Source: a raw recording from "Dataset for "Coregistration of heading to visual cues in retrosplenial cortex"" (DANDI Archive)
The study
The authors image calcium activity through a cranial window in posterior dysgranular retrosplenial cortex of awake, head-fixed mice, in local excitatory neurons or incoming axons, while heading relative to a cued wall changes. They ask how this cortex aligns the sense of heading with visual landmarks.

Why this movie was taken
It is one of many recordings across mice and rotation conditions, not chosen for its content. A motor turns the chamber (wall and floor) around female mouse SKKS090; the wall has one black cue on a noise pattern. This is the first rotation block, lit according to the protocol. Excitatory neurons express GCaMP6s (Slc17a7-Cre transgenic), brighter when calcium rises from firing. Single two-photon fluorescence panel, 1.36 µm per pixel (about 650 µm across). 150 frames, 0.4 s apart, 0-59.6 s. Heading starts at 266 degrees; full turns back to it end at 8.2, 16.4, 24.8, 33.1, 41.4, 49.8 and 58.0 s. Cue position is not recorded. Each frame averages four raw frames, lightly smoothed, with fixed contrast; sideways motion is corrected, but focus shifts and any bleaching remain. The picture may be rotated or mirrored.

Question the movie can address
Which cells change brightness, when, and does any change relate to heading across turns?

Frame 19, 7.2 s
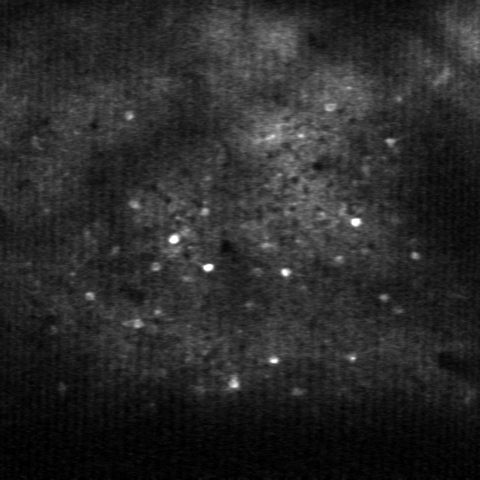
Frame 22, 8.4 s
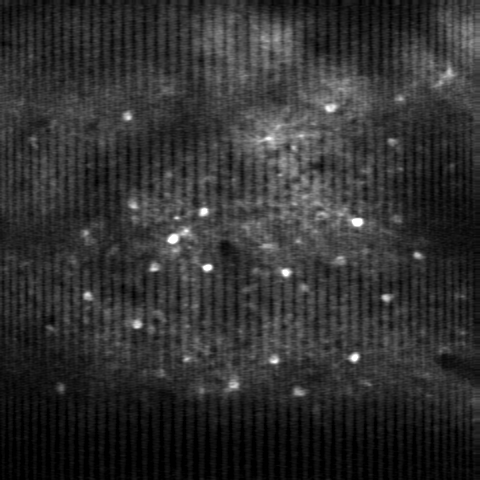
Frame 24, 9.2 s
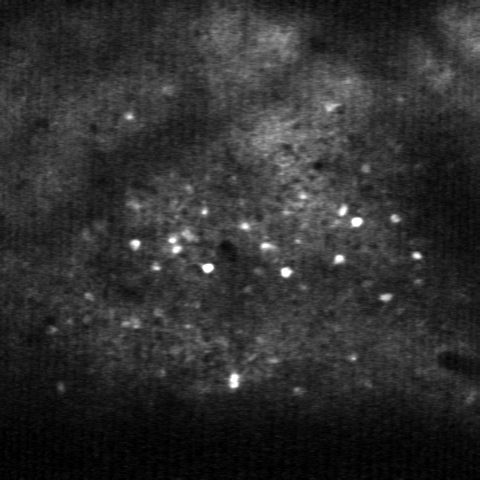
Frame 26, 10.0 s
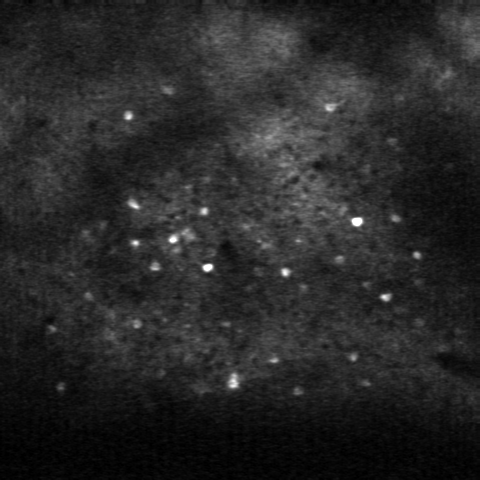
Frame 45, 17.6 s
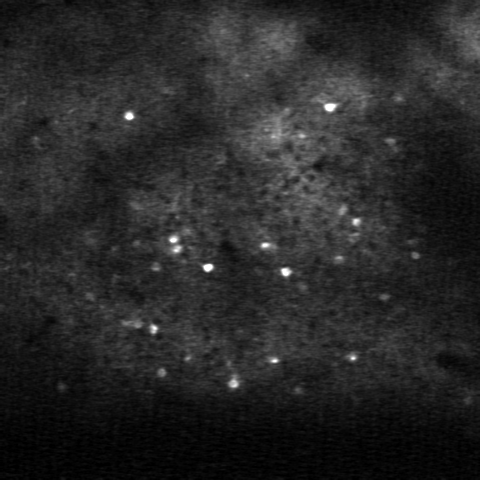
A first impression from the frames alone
An earlier tuning candidate peaks near the start heading at four successive turn boundaries, then weakens. Note 5 named a mid-field cell as a candidate, and no later note follows it under that name; I take it to be this neuron. In the frames it is intense at 7.2-9.2 s, dim at 11.6-15.2 s, intense at 16.8-20.4 s, dim at 22.0 s, bright at 24.4 s, dim at 27.2-30.4 s and intense at 33.6-35.6 s. The turns closed at 8.2, 16.4, 24.8 and 33.1 s. The last peak matters most because no depth episode occurs then. Afterwards the pattern breaks: it is bright early at 38.8 s, faint at 41.6 s, moderate at 50.8 s, nearly absent at 54.4-57.6 s and a faint ring at 59.6 s. Inference: a broad preference near the start heading whose gain or reference drifts over the block, or slow state-dependent firing that happened to match the turn period. Two of the first four peaks overlap depth episodes, so the evidence is suggestive only.

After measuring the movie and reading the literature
Neuron's repeated flares overlap field-wide activity bursts
One neuron did flare near the same heading on four successive chamber turns, but it was also active at 8 of 9 field-wide activity bursts in two recordings, and since those bursts themselves favour certain headings, the data cannot say whether heading or a shared state drives it.

The note concerns one neuron. Its brightness changes are real: strong peaks at 7.2-9.6, 16.4-21.6, 24.4-26.4 and 33.2-36.0 s, near four successive turn ends. It then peaks early at 37.6-40.4 s, falls through 41.4 s, partly recovers at 49.2 s and is near background at 54.8-57.2 s. Over all eight passages of the start heading it was strong in four, weak in two and without a peak in two, including the first. The rim gives the same course and tissue structure is stable. Averaging four raw frames, smoothing and display clipping can round and flatten peaks but could not create changes of this size lasting seconds; the 60 s excerpt limits the test to seven turns.

What cannot be tested comes first. There is no behaviour, no darkness and no cue position, so no cause can be assigned. Heading tuning is neither shown nor excluded. Against it, the core signal misses significance over the block (p=0.065), fails before 36 s (0.065) and after (0.81), and fails with field-wide bursts masked (0.41). For it, reliability reaches p=0.028 and the 96th percentile of cells, and omitting the silent first passage, a choice made after seeing the trace, gives p=0.016 even with bursts masked. About a quarter of cells pass p<0.05 in this mouse, so 0.028 is not special.

The cell also carries activity shared with the field. Measuring background over 100 pixels away, it was active at 5 of 5 bursts here and 3 of 4 in a second block of the same cells, r=0.54 and 0.68. This is not the whole story: only 1 of 9 core onsets here began with a burst, 46% of its inferred activity fell in burst frames, and 29 of 120 cells are more strongly coupled here. More important, the background is itself heading-related in both blocks (p=0.002, 0.003). Removing shared activity abolishes reliability, but that may remove heading signal too.

In the second block the cell fires around 36-153 degrees. That looks like failure to repeat, yet other cells shift by 198-216 degrees, similarly to this one, as do the bursts. The population seems about 105 degrees ahead in turn 5, one turn of seven, but this does not survive modelling the bursts.

I therefore rate shared activity of unknown origin most likely (55%) and weak heading tuning next (33%). Nearest opened paper: locomotion modulation of retrosplenial neurons. The source paper describes reliable heading cells, not this. Nothing general is left as new.

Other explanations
(1) Weak, unreliable heading tuning near 240-340 deg, alone or shared with the field, about 33%. For: the favourable tests in the observation; the 33.2 s peak at 273 deg with no burst; background itself heading-related; this cell's shift between blocks (203 deg raw, 252 residual) resembles the 198-216 deg shift of 118 other cells (permutation p<0.001; 59 thinned cells p=0.007); both blocks aligned p=0.001. Against: the first passage is silent; bursts shift between blocks by a similar amount; after removing shared activity reliability is 0.01 (p=0.37) and -0.03 (p=0.61) and aligned p=0.49. That regression may remove real heading signal, because the background is heading-related. (2) Network reference slips in turn 5, about 8%. For: in 1 of 7 turns the other cells read about 105 deg ahead (score 0.21 vs -0.09 at zero; also). Against: dominated by the 38.8 s burst; with bursts modelled, scores are <=0.10 and no clear offset remains, though turn 4 and turn 5 then fit poorly at zero too; a slip does not predict both the 33.2 s and 37.6 s peaks. (3) Gain drift only, about 3%: does not explain the extra peak. (4) Focus, neuropil bleed, stripes, bleaching or averaging, about 1%: ring stays 582-1062 while the cell moves from 0 to over 3900; tissue pattern stable.

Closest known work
Nearest opened: PMC7438634 (passages): RSC CaMKII neurons are locomotion modulated, more than V1, and combine it with vision; same kind of state coupling, but running was measured and heading was not. PMC10082791 (parts): same dataset; reliable heading cells and coherent remapping. PMC9512619 (passages): spontaneous fidgets evoke responses across visual cortex; similar field-wide events, other areas, behaviour recorded. PMC10932540 (passages): RSC preferred directions less stable than thalamic (r 0.79 vs 0.93) with a stable cue; electrophysiology, no bursts. PMC10060160 (passages): thalamic network gain and drift under cue conflict and darkness. PMC10238096 (not opened, abstract only): arousal-linked axonal signals across dorsal cortex. Left as new: only this one cell's time course; nothing general.

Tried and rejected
Whole-trace circular shifts gave p 0.12-1.0 but are weak for a periodic signal; per-turn shifts were used. All-cell reliability: 24-27% of 120 cells pass p<0.05 in this mouse's two movies (20-21% after removing shared activity) and 8-12% in the other mouse, so a nominal 0.03 is common. The test detected 40 of 40 simulated heading cells, but these were cleaner than real cells. Raw frame correlation as focus index is driven by stripes; replaced in a check. One decoder run failed with a shape error. An earlier draft said the cell mostly follows bursts and gave a wrong block length; the onset counts in a check do not support 'mostly', and both are corrected.

